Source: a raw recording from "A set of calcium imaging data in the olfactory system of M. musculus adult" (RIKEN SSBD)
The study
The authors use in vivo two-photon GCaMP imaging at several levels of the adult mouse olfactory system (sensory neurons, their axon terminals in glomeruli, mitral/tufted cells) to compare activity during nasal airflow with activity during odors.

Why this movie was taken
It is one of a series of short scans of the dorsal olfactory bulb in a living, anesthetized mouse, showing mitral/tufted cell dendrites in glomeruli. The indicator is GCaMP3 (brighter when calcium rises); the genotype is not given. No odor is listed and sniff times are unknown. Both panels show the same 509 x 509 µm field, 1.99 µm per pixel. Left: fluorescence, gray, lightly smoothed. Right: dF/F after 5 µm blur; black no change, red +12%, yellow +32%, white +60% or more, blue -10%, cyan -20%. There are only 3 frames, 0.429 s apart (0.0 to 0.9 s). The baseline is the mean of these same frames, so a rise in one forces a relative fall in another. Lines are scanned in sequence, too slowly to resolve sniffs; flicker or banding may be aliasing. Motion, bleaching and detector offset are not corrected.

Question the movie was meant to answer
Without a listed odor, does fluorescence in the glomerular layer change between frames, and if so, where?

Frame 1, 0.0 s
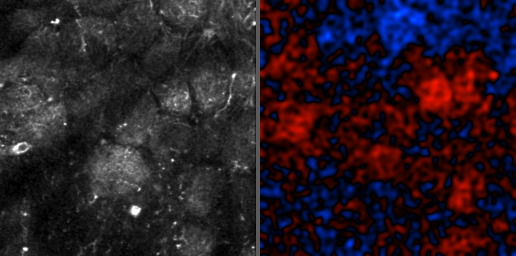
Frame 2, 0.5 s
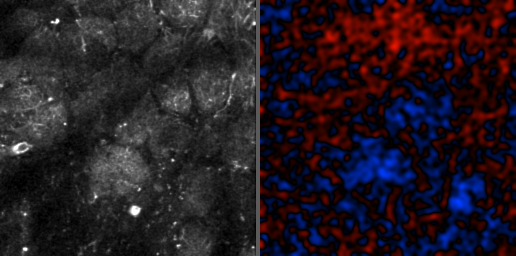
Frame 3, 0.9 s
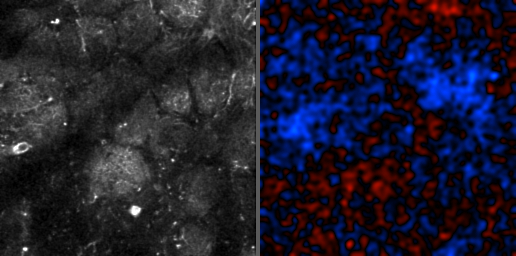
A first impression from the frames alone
The three-frame courses change in an ordered way with scan line, as if a rolling scan sampled one shared rhythm. Seen: the sign sequence over 0.0, 0.5 and 0.9 s shifts systematically down the field. The top edge runs low, high, high. The glomeruli just below it run low, high, low. Dim tissue above the compact glomerulus runs slightly high, high, low. The compact, neighbouring and left glomeruli run high, near or slightly below mean, low. The below-centre and lower-right glomeruli run high, low, partly recovered. By eye this is a single phase advancing roughly in scan order, and frame 3 alone alternates high, low, high from top to middle. Known: lines are scanned in sequence, and faster scans in this series are reported to cycle near 2.9 Hz. Inference: much of the apparent opposition between upper and lower glomeruli could be one respiration-like rhythm shared by many receptor channels and read at different times. The scan lines may then hold timing information that the frame rate lacks. Three frames and a baseline made from them leave the period ambiguous.

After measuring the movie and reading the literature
Slow scan turns a breathing-like rhythm into bands
In this slow scan of a mouse's smell centre, upper and lower regions seem to brighten at different times, probably in large part because the laser reaches each line at a different moment of one fast, possibly breathing-driven rhythm, although neighbouring glomeruli also differ somewhat in their own timing.

Two decisive tests could not be run: rotating the scan axis and comparing with a breathing trace. A third, repetition in another slow full-field movie, came out undecided. What follows is limited by that.

Mitral and tufted cells follow breathing even without odor (PMC7378796; PMC7073388). A slow scan cannot follow that rhythm frame by frame, yet each line catches it at a particular moment. The question is whether the apparent opposition between upper and lower glomeruli is just that.

The observation holds. Down the field the three-frame course turns steadily from low-high-high, through low-high-low and high-mean-low, to high-low-recovered. ROI changes of 5-10% exceed standard errors near 1%, and in-plane shifts are at most a tenth of a pixel. The order fails at the bottom-right.

The best evidence for line timing is strip 08, fast enough to resolve a 2.93 Hz rhythm. Its phase advances along the lines in 9 of 9 windows, 1.5-3.3 degrees per line where 1.7 is predicted, and across columns in no consistent direction (5 of 9 positive). Its weak second harmonic did not show the doubled phase that a delay predicts. Strip 14 is mixed, 6 of 9 windows.

In the main movie 10 of 12 ROIs fall within 60 degrees of one line-timed 2.92 Hz rhythm. The tile fit explains 0.705 of variance with line times, 0.643 without, 0.453 reversed and at most 0.615 shuffled. Simulations on the movie's noise show that fields without line timing should favour the no-roll model by 0.14-0.21; the data favour roll by 0.06.

Movie 88 does not settle it. Its pattern looks alike, but 41% of variance is a whole-field decline, the tile models tie (0.764 against 0.772), and 7 of 10 ROIs align within 60 degrees, slightly worse than with no line times (R 0.52 against 0.60).

The rhythm also lacks a single phase. The compact glomerulus and its neighbour share lines but differ by 66 degrees, and simulations suggest scatter of roughly 30-60 degrees. That fits known diversity in sniff phase. Three frames cannot fix the frequency; 2.9 Hz is borrowed from the strips, the line time is inferred, and the respiratory cause is untested.

So for this one movie, sequential scanning of a rhythm of known kind is the likely main source of the order, with glomerular timing added. The record already warns of aliasing; the source paper could not be read. The use is cautionary: slow frames like these should not be read directly as opposed glomerular responses.

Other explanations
1. Real spatial arrangement of glomerular phases with no line-timing role (about 12%). For: movie 88 fits slightly better without line timing. Against: in the main movie line times help, and strip 08 shows the line-axis advance in 9 of 9 windows but no consistent column-axis advance.
2. Bleaching or slow whole-field decline: a partial contributor. Shared frame offsets take 9% of variance in main and 41% in movie 88. A monotonic fall cannot make the frame-2 peaks and troughs.
3. Axial brain motion locked to breathing, instead of calcium, as source of the rhythm (about 10%). In-plane shifts are at most 0.1 px; axial motion is unmeasured. Differing glomerular phases argue for calcium. Line timing would order it too, so this rival concerns the cause and not the sampling.
4. Detector or laser banding (under 3%): regions on the same lines differ in course.
5. Photon noise (under 1%): about 15% of tile variance in main, 6% in movie 88.
6. Processing. Subtracting the three-frame mean forces opposite signs within each pixel, but cannot by itself make the sequence turn with line. Display smoothing and 8-bit compression are far smaller than the ROI size. Sequential scanning is the projection that we think made the pattern.

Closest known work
Nearest opened: PMC7378796 (passages): odor-free sniff-locking of OSN terminals and mitral/tufted cells in anesthetized mice with GCaMP6f, and a spread of preferred phases. Same: the rhythm and phase diversity. Differs: sniff traces available; no line timing in the passages read. What is left as new is only the worked example of that kind of rhythm being turned into bands by line timing in this dataset.
PMC7073388 (opened at passages): respiration-locked calcium fluctuations in glomeruli, GCaMP3, including mitral/tufted cells of Pcdh21-Cre mice, with and without odor. Differs: no line readout in the passages read.
PMC3610170 (opened at passages): sniff times inferred from global mitral/tufted fluorescence; each sniff gives a small response in all glomeruli. Differs: frame-level; anesthetized breathing 0.79 Hz.
PMC6230988 (opened at passages): respiration aliased in rodent fMRI, slices sampling different respiratory phases. Same sampling logic; different signal.
PMC5179112 (not opened; abstract): odor-free mitral/tufted activity synchronizes with respiration.
PMC6597857 (opened for two words, no match).

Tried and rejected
Frequency from three frames alone: not unique. Without a shared offset the best forward fits are 0.95 and 2.5 Hz elsewhere ranked below the reversed scan at 1.9 Hz: main 0.596, 0.683 and 0.713 respectively.
Movie 88, same test: 0.755 at 0.65 Hz against shuffled maximum 0.753, and 0.51 at 2.9 Hz, under the shuffled maximum of 0.539. With the offset removed, 0.764 beats shuffles (maximum 0.735, p=0.005) but not no-roll, 0.772. ROI alignment p=0.031, but R 0.52 with line times against 0.60 without.
Strip 14: peak at 2.906 Hz barely exceeds others; slope 60 degrees over 27 lines against 45 predicted, positive in 10 of 16 column blocks and 6 of 9 windows. Not counted.
Strip 08 second harmonic: 32 degrees, not double the fundamental's 42.
Strip 08 slow band (0.1-1.2 Hz): 11 degrees, as expected smaller than at 2.9 Hz.
Independent phase per ROI against shared phase: saturated with three frames; judged by same-line pairs and simulation.
ROIs were hand-placed after seeing the movie, so their permutation p-values are descriptive.
Not possible: rotated scan, breathing trace.

